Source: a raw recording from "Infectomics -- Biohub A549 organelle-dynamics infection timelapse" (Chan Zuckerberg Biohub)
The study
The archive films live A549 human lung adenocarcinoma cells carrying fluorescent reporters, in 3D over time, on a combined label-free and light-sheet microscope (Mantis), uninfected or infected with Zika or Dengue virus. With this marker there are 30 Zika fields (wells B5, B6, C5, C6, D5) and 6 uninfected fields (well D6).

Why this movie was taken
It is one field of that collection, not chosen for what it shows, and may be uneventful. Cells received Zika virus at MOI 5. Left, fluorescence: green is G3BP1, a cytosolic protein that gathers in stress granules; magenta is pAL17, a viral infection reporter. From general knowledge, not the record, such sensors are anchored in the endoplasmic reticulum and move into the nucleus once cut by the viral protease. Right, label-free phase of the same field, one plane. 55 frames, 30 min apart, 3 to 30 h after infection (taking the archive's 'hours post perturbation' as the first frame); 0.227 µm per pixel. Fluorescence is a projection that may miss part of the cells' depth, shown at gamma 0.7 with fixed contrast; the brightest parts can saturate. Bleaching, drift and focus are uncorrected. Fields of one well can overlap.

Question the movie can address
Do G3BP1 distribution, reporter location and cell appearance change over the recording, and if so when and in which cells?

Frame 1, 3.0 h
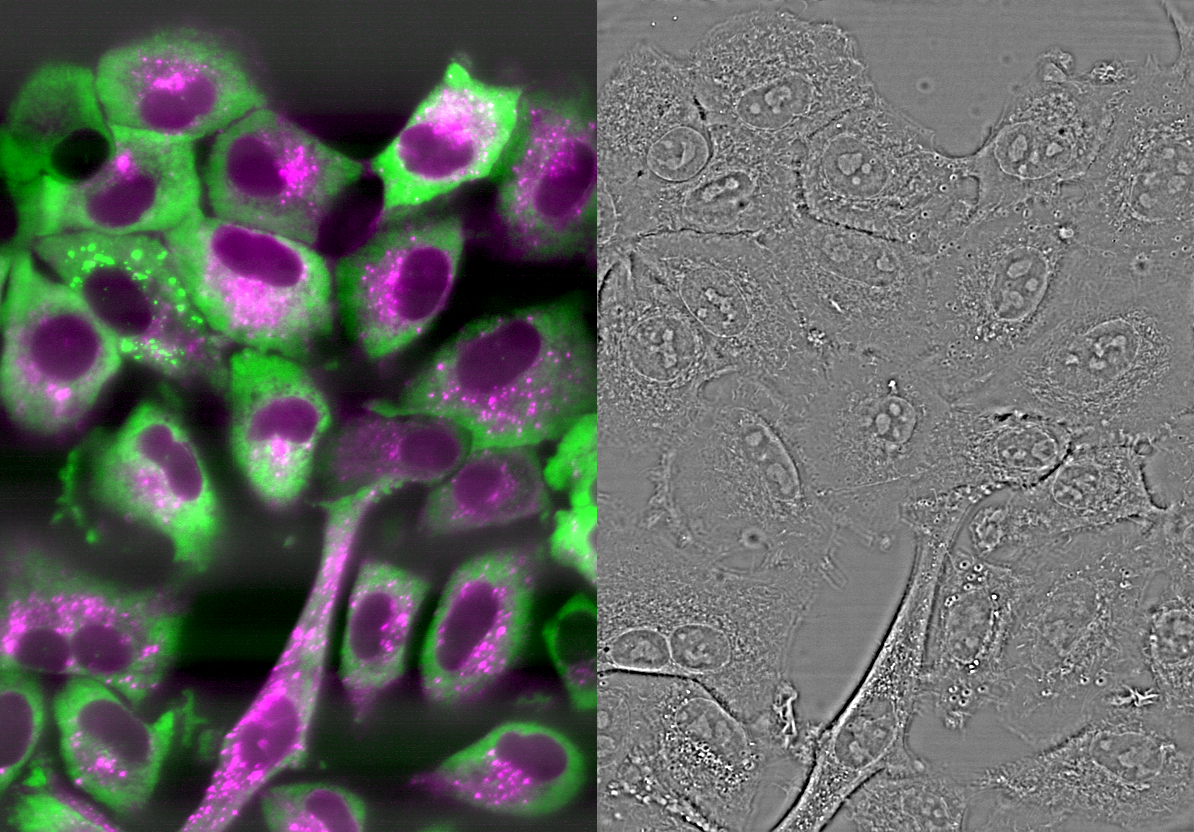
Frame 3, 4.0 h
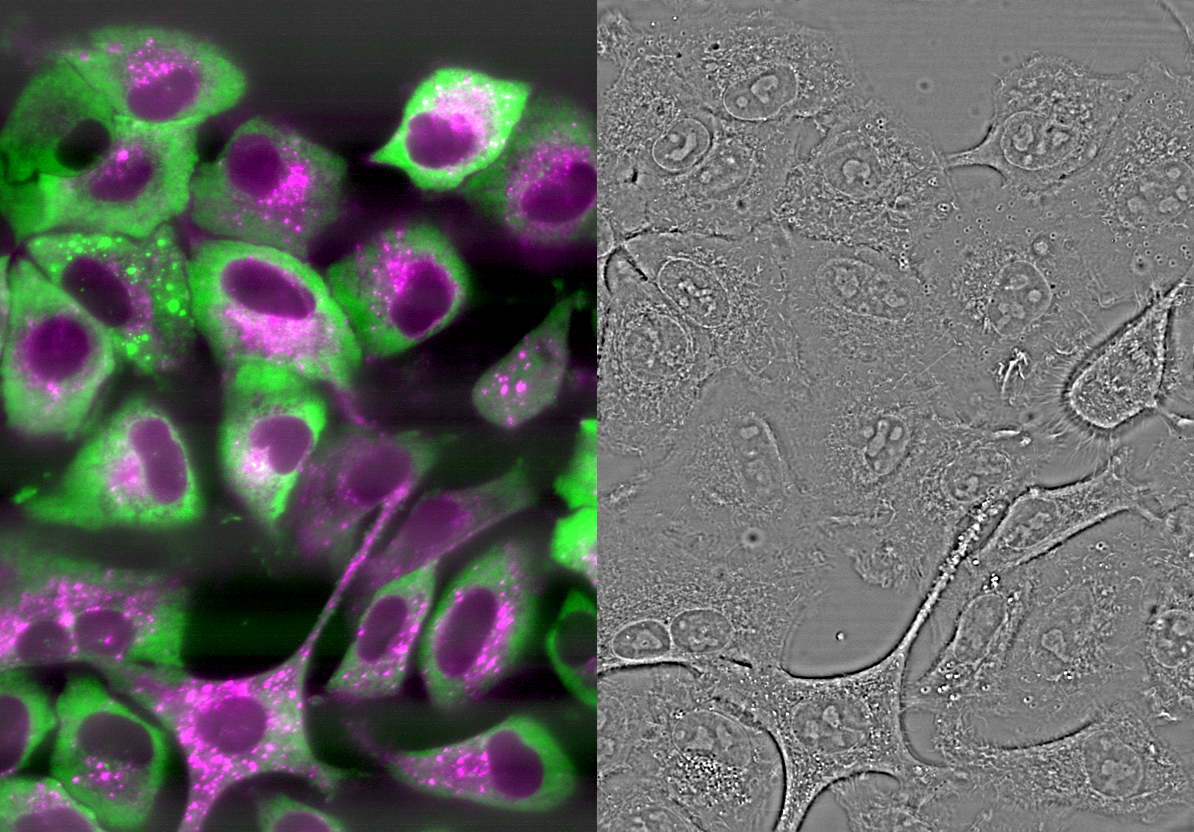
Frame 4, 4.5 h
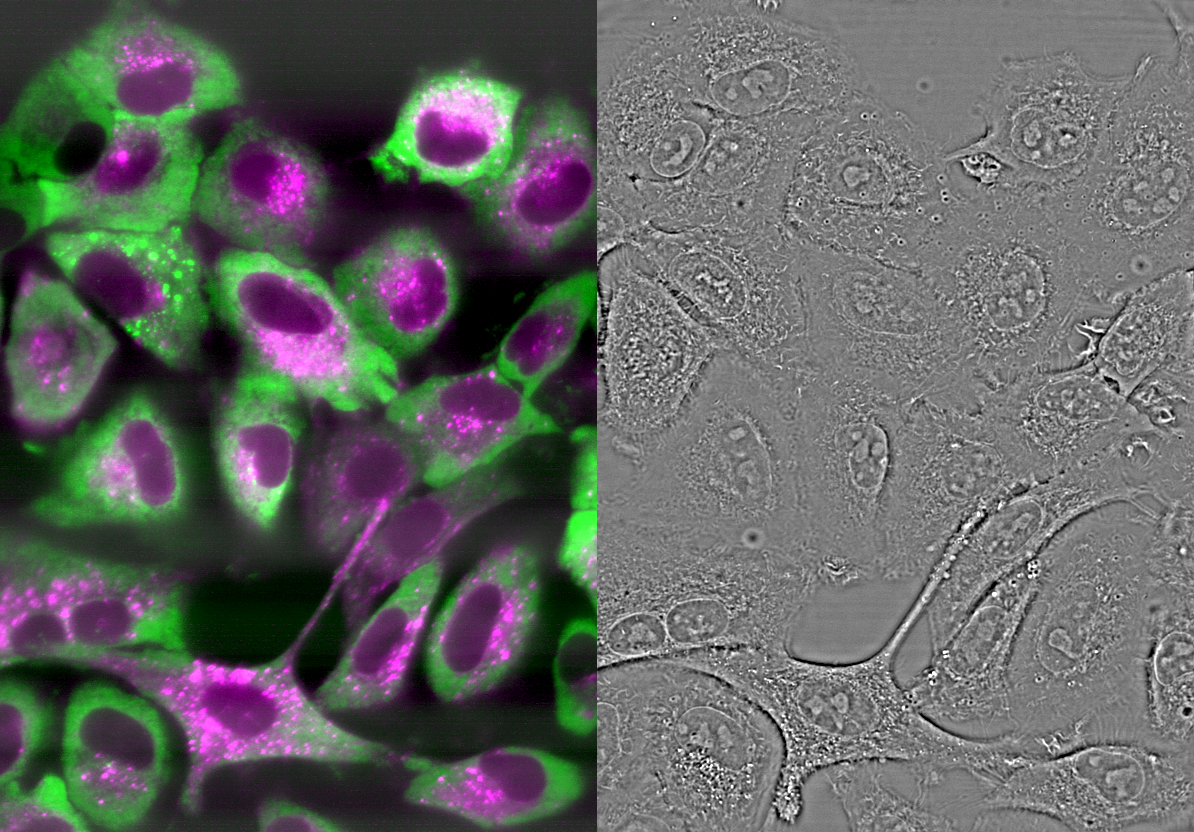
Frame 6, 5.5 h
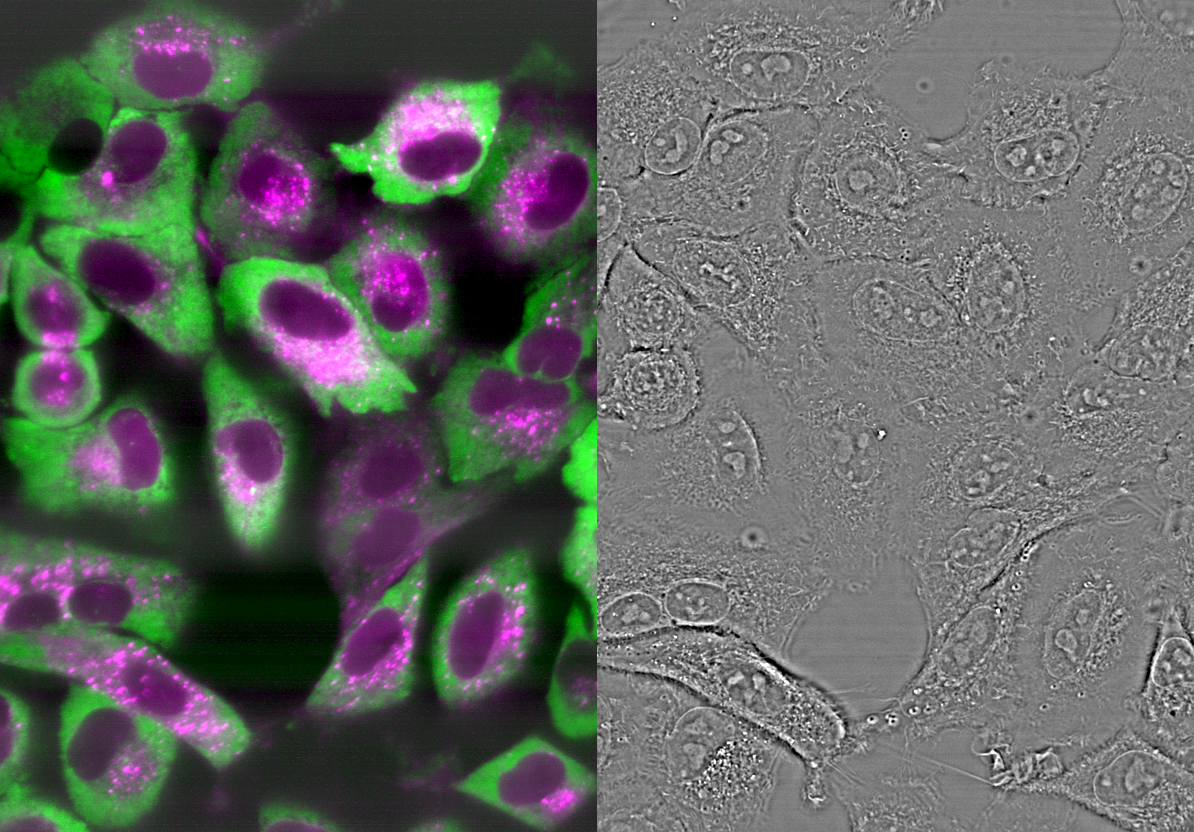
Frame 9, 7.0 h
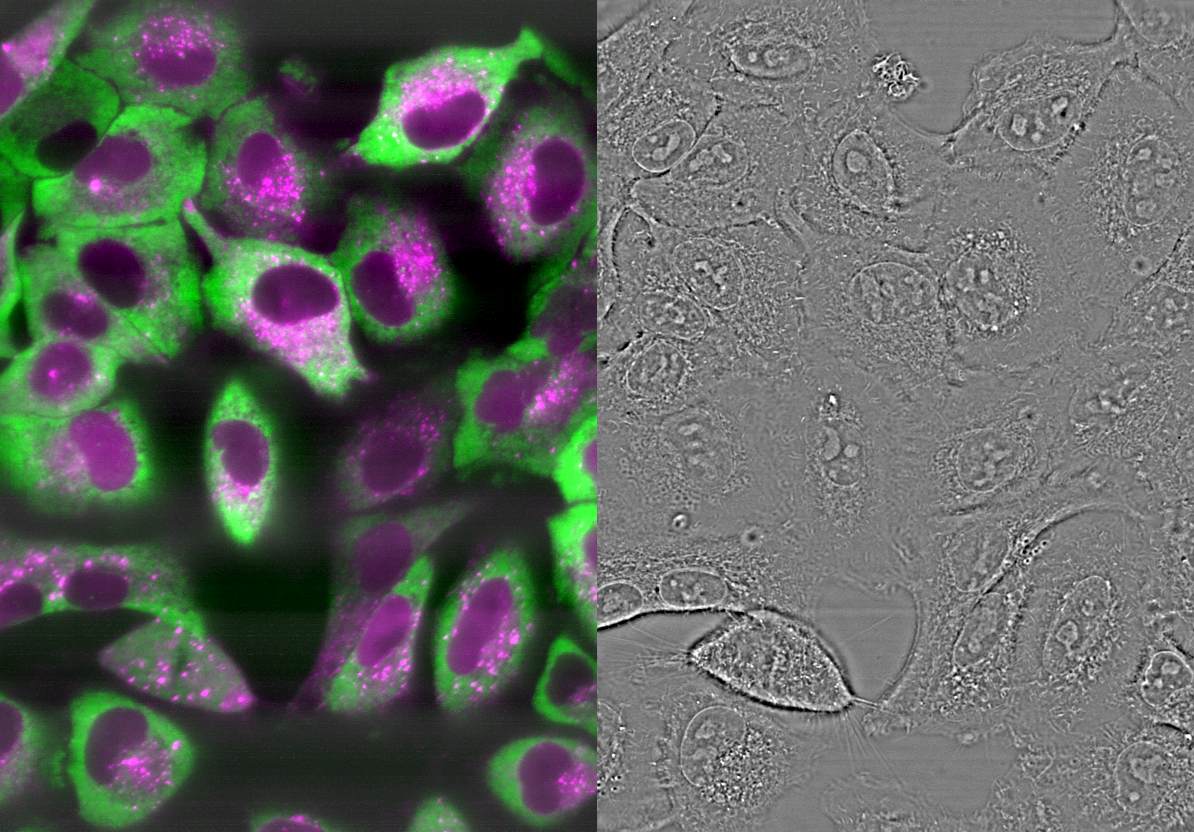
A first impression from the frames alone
The early stress-granule cell apparently founds a lineage that never switches on the infection reporter. Seen: this cell starts with many G3BP1 granules and loses them by 5.0-5.5 h. By position and outline it is apparently the left-cluster cell that rounds at 17.5 h and gives two daughters at 18.0 h. Its nuclear pAL17 stays at baseline and both daughters remain dim-nucleated and smooth at 30.0 h, while cells in contact with them become strongly positive. The notes treat the early granules and the late mitosis as unrelated cells. Known: stress granules accompany arrested translation, and the first step for an incoming flavivirus genome is translation. Inference: an early stress or sensing episode may have blocked the incoming genome or primed antiviral genes, so that the lineage stayed non-productive and kept cycling. It is one cell, its left neighbour's daughters (no granules seen) are also dim, and chance or weak reporter cleavage remain possible.

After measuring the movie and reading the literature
Early stress-granule cell and daughters stay reporter-negative
One cell that briefly packed a stress protein into granules three hours after Zika virus was added later divided, and neither it nor its two daughters showed the infection signal by 30 hours, but equally dark neighbours without granules mean this one case does not show that the granules protected it.

First, what is missing: no test of cause could be run. There is one clean lineage, no viral RNA, no perturbation, and too few early-granule cells in the films opened to compare fates.

What is seen. The first reader linked two events: a cell full of G3BP1 granules at 3 h and a healthy division in the same cluster at 17.5 h. Stepping through the frames shows that they belong to the same cell. Its granules fade by 5.0-5.5 h, its smooth cytoplasm and dark nucleus stay among the same neighbours, and it rounds at 17.5 h and gives two daughters at 18.0 h. One daughter stays, the other moves to the left edge, and both can be seen at 30 h.

The infection reporter stays out of their nuclei. Nuclear pAL17 above background is 0.05-0.13 in the mother and 0.08-0.12 in the daughters, while the same measurement finds 0.69 and 0.97 in the two sisters to the right. Bleaching and drift do not explain this, since neighbours rise under the same light and shifts are small. Projection would add light to a dark nucleus, not remove it.

What speaks against a protective role. The left neighbour's two daughters never showed granules in this film, yet are equally dark (0.10 and 0.09), and the dark cells lie side by side, as in a patch that escaped infection. Apart from the two daughters, 4 of 19 sampled points were this dark. The granule cell also began with some of the lowest reporter of 23 sampled points. Granules appear later in many reporter-positive cells.

Among four other infected fields, one early-granule cell was found by eye, in B6. Its granules lasted from 4.5 to 9 h and returned at 20 h. It did not divide, and its final nuclear reading of 0.28-0.34 overlaps weak positives, though blur and perinuclear reporter contribute. It is not a repeat. None was seen in sampled frames of one uninfected field, which cannot set a background rate; the automatic screens failed, so rare cells may be missed.

What is known. eIF2alpha phosphorylation and stress granules oppose Zika (PMC11236161, abstract), and bystander granules are described for a calicivirus (PMC8976915). I found no report following an early granule episode to a reporter-negative lineage. The observation is real and well tracked; its cause is untested, and coincidence within an uninfected patch is most likely. Comparing early-granule cells across all thirty fields would settle it.

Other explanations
1. Early stress or sensing blocked the incoming genome or primed the lineage (about 8%). For: temporal order in 1 lineage; literature that eIF2alpha phosphorylation and stress granules oppose Zika. Against: the second early-granule cell (B6) ends at 0.28-0.34, within the range of weak positives; granule-free neighbours are equally dark; many reporter-positive cells later carry granules, so granules are compatible with infection.
2. Bystander or uninfected cell responding to secreted signals or handling stress (about 14%). For: bystander G3BP1 granules are published for another virus. Against: only one cell of the field shows them at 3 h, early for a paracrine wave; viral RNA not measured.
3. Infected but reporter-blind, from low reporter level or poor cleavage (about 8%). For: its starting pAL17 was among the lowest of 23. Against: division and no vacuoles or death to 30 h; some weakly expressing cells brighten in the nucleus (0.46 in the central elongated cell, whose early track I did not complete).
4. Tracking error, bleaching, drift or saturation: rejected. Tracking is continuous, estimated shifts are at most 4 pixels between frames, and neighbours brighten under the same illumination; dark nuclei are far from saturation. Projection: granules leaving the imaged slab could fake their loss, but the smooth green cytoplasm persists; light from cytoplasm above or below a nucleus would make it look brighter, not darker. A nucleus partly outside the slab could read low, but the whole dark outline is visible throughout.

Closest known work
Nearest opened: PMC8976915 (passages). In feline calicivirus infection, bystander cells form G3BP1 granules by a paracrine route, linked to antiviral activity, with fast assembly and disassembly. Same: transient G3BP1 granules in cells without sign of infection. Differs: other virus; conditioned medium; no lineage followed. What is left as new is only the descriptive link, in one Zika-exposed lineage, from an early granule episode through division to reporter-negative daughters.
PMC6613768 (opened at passages): Zika disrupts arsenite-induced stress granules, and stress granule proteins act for and against viral expression; granules counted in infected and uninfected fixed cells. Differs: no live fate.
PMC11236161 (abstract only): Zika NS2B with PP1alpha promotes eIF2alpha dephosphorylation, inhibits granules and promotes replication. Differs: no single-cell fate.
PMC5225315 (abstract only): dengue and Zika repress host translation uncoupled from stress responses.
PMC7008361 (abstract only): RNase L-dependent bodies, another class of small granule.
PMC9640912 (abstract only): live protease-cleaved reporter for dengue in single cells.
Oscillating granules in hepatitis C infection are remembered by me but were not retrieved: a lead only.

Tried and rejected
Two automatic puncta screens over whole fields were discarded: they flagged cell edges and texture everywhere and did not single out the visible granule cell, so they cannot support an absence. A third returned nothing. The searches for other early-granule cells therefore rest on viewing sampled frames and may miss some. A nuclear measurement with automatic refinement often slid to its window edge and was replaced by fixed discs with a visual check. In B6 the fixed disc partly sits on perinuclear reporter and the nucleus blurs late; its darker lobe reads 0.14-0.23 throughout while the disc ends at 0.28-0.34. An earlier estimate that two of two early-granule cells stayed dark was dropped, because B6 fails the cut used for its own field (under 0.20). Nuclear/cytoplasmic ratio is imperfect: a dim B6 cell with nuclear 0.06 gave 2.2. Only one uninfected field was opened, so the background rate is unknown. Two further control folders were present in the sandbox but not used, as five movies are the limit.

